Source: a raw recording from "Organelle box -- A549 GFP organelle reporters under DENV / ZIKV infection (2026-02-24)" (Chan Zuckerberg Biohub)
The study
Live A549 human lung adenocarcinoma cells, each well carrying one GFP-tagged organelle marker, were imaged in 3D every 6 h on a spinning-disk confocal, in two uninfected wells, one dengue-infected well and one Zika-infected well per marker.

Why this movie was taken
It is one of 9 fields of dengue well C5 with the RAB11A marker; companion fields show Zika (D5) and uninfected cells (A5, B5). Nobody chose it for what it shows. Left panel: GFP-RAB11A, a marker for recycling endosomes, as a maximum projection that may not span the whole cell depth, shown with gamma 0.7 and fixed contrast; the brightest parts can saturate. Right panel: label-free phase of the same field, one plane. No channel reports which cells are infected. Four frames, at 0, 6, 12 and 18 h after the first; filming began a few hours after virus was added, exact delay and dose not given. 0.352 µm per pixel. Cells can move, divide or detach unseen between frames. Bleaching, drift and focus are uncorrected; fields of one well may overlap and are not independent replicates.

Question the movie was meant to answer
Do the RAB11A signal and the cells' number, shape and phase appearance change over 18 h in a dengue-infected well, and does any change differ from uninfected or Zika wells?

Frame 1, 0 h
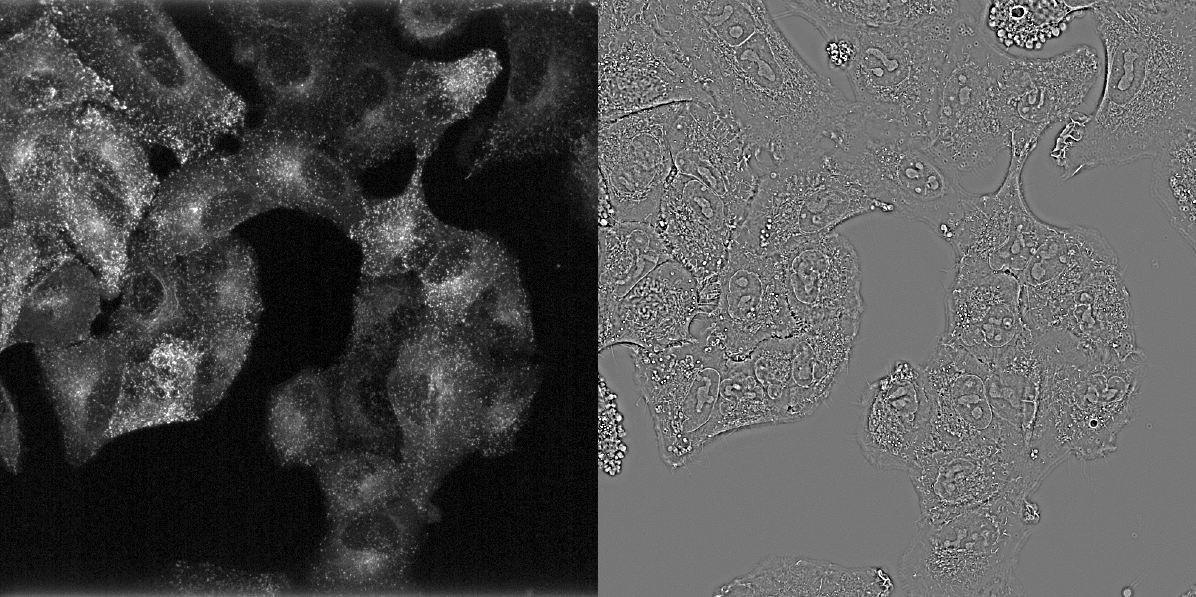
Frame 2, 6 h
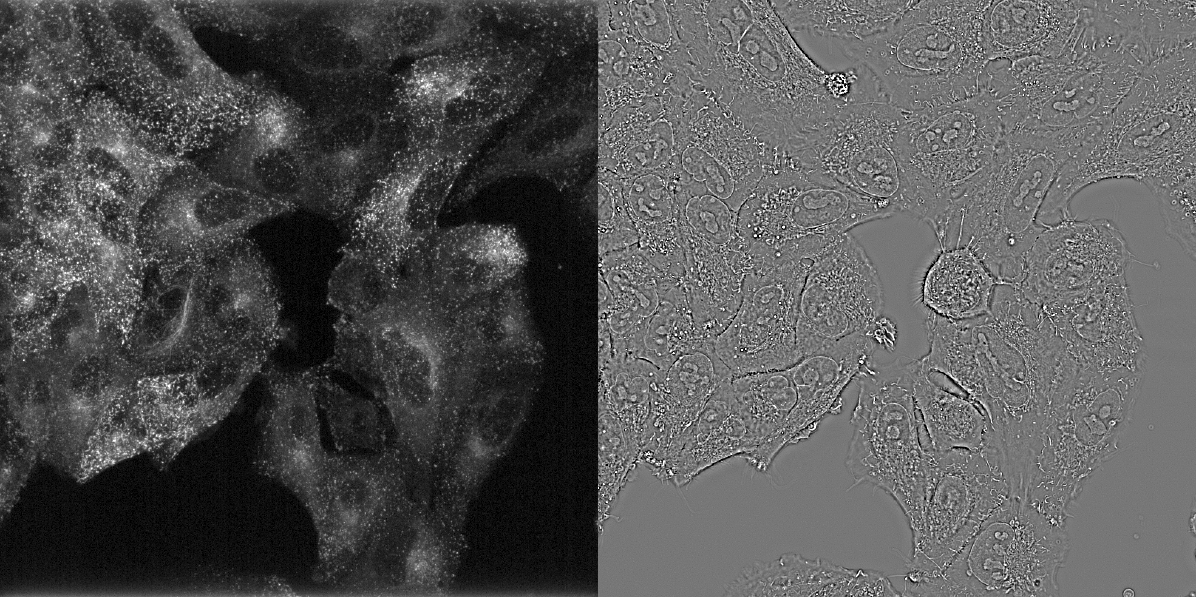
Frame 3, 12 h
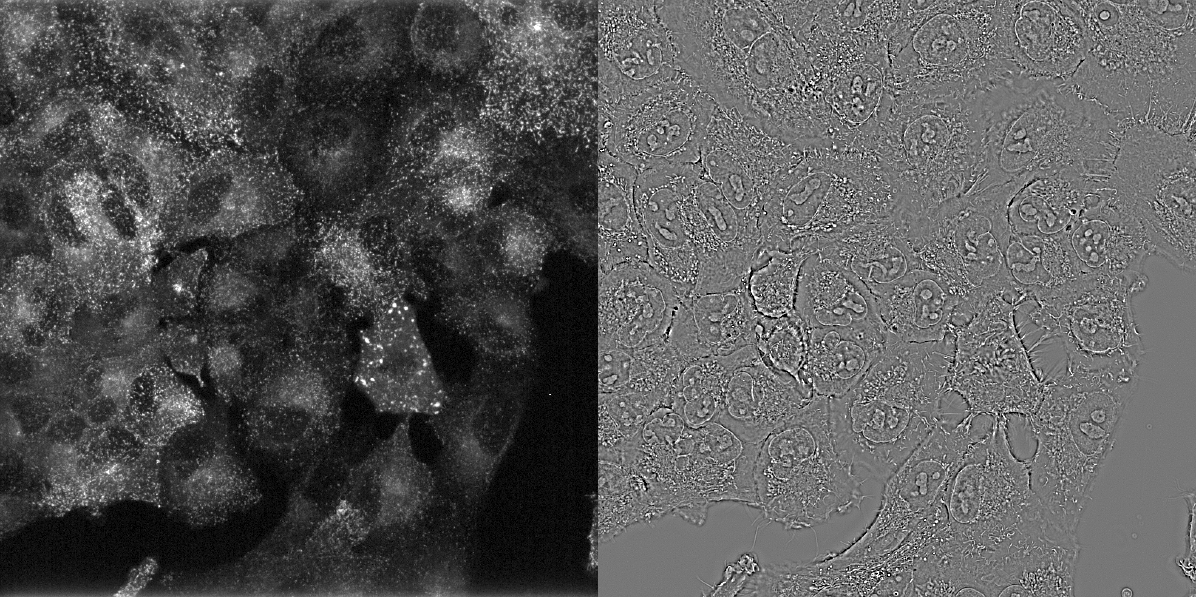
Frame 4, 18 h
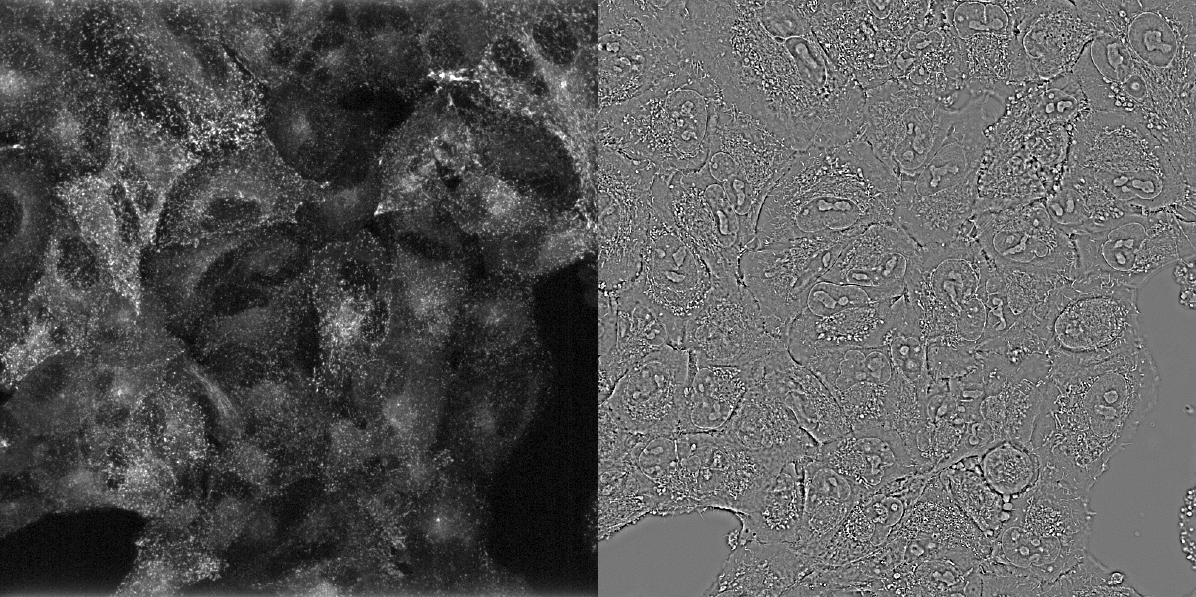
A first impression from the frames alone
Fine RAB11A puncta replaced by about 20 large bright peripheral bodies in one retracting cell. Seen: at 12 h one cell holds large, very bright RAB11A bodies, mostly near its border, over an even haze. It has few fine puncta, no cluster beside a nucleus and no clear nuclear outline, while neighbours keep ordinary puncta. Nothing like it is visible in its place at 6 h or 18 h. Known: Rab11 membranes can gather in large peripheral bodies during mitosis in other cells, and a dividing uninfected cell here looks similar. Inference: recycling endosomes probably cluster or fuse as the cell enters division. The unusual part is that the cell is angular and still spread rather than round. This leaves room for an early mitotic stage, stress-induced endosome fusion, or an infection effect.

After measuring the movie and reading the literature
Large recycling-endosome bodies in one probably dividing cell
In one lung-cancer cell that is probably entering division while still flat and angular, the recycling-endosome marker forms about 20 large bright bodies; one of five dividing-looking cells in uninfected wells that could be cleanly compared shows a milder version, so nothing here points to dengue.

The limits first. This is one cell in one frame. No chromatin label, infection stain, short-interval movie or z-stack was available, so mitosis is inferred and its causal link to the bodies is untested. None of ten other mitotic or possibly mitotic cells matched it, and the claimed edge preference was not significant (p = 0.12).

What is seen is real. A549 cells here usually carry recycling endosomes as fine dots, often with a cluster beside the nucleus. At 12 h one cell holds 20 large bright bodies over an even haze, 21.9 per 1000 µm². Only 2 of 360 comparison discs from six movies were as high in both density and contrast. Fine dots are thinned, not replaced: 16 per 100 µm² against a general median of 21, and 14-21 in other mitotic-looking cells.

The phase image gives the likely setting. Neighbours show nuclear rims and nucleoli in the same plane; this cell shows neither. Its centre holds short rod-like objects over dimmer GFP, and its edges are pulled in on retraction fibres. This looks like prometaphase before rounding. Angular cells of mitotic appearance also occur in two uninfected movies, one with two bright cells in its place 6 h later, so shape is not a dengue sign.

Are the bodies mitotic? One uninfected rounded cell with a plate-like centre has discrete bodies near its edge, 12.9 per 1000 µm². It is the only clean, milder match. A dengue-field cell scoring 13.0 probably borrows a neighbour's puncta. The other eight scored 0-10.7, including clumped protrusion signal in one.

The nearest opened paper, PMC12852427, describes mitosis-specific bodies that enclose Rab11 membranes, 0.8-1.9 µm wide, in about 40% of prometaphase cells and halved in number by metaphase. That could explain one rich cell among many poor ones, but I could not stage the cells. It reports clear peripheral placement and emergence with rounding, both different here. A live, still-spread A549 example is all that is left as new.

The maximum projection can merge bodies, hide their depth and blur their true distance from the edge; saturation and gamma distort size and contrast. These affect the numbers but hardly explain one cell differing from its neighbours. Aggregates, autofluorescence, retraction in interphase, and a dengue or stress effect are weaker but not excluded.

I put mitotic recycling bodies at about 70%, a new case of a known kind. The archive record does not report it.

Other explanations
1. Dengue or stress effect on recycling endosomes, alone or added to mitosis: about 12%. For: the strongest example is in the dengue well, and mitosis alone did not give it in 10 cells. Against: one cell; a milder uninfected example; neighbours ordinary; no infection readout. Not excluded.
2. Interphase cell retracting or dying, with endosomes fused: about 8%. For: angular shape on retraction fibres. Against: no nuclear rim or nucleoli, no blebs, rod-like central objects.
3. GFP-RAB11A aggregates in a highly expressing cell: about 6%. For: bright, compact, partly saturated bodies. Against: mitotic cells with brighter haze (260-302) have 2.5-7.1 per 1000 µm².
4. Autofluorescent bodies, or projection/display artefact: about 4%. Projection could stack bodies from several depths, merge neighbours into larger ones and blur true edge position; gamma and saturation change apparent size and contrast. Neither readily makes about 20 bodies in one cell and not its neighbours. Bodies have no phase counterpart (local SD 35.7 against 35.2), which speaks against refractile debris but does not test autofluorescence.

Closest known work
Nearest opened: PMC12852427 (passages). Same: large (up to 2 µm) Rab11-containing bodies specific to mitosis, from prometaphase (about 40% of cells), number roughly halving by metaphase; in NRK, BHK21, HaCaT, RPE-1 and REF52. Differs: fixed uninfected cells, Annexin A2 as main marker, emergence together with rounding, clearly peripheral, not clearly detected in HeLa; A549 not in the passages read. Left as new: a single live A549 example in a still-spread cell.
PMC4030695 (Hehnly and Doxsey 2014): tried, not in the open collection; known here only as cited in PMC12852427.
PMC6163544 (abstract only): RAB5 vesicles cluster at spindle poles in mitosis; different marker and place.
PMC9106588 (abstract only): adhesion disassembly at mitotic entry, rounding and retraction fibres; no Rab11.
One dengue/Rab11 search returned no dengue paper describing such bodies.

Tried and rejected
Counts in 45 px windows and a local-haze scan did not single out the target: crowded interphase puncta scored as high. A stricter compact-body search ranked it second of 133 windows at 12 px minimum, second of 91 at 16 px and joint third of 182 at 8 px; settings were chosen after seeing the target. The higher-ranked DENV_5 window is a saturated cell protrusion with crowded puncta. The random-disc comparison mixes cells, overlaps and is not independent replication. Peripheral bias: tested, not significant. Mitotic cells and outlines were picked by eye; two of the ten are doubtful and at least one is contaminated by a neighbour. Gallery cells with nuclei or blebs were left out. A double-nucleus cell nearby at 18 h was not accepted as progeny: not tracked.

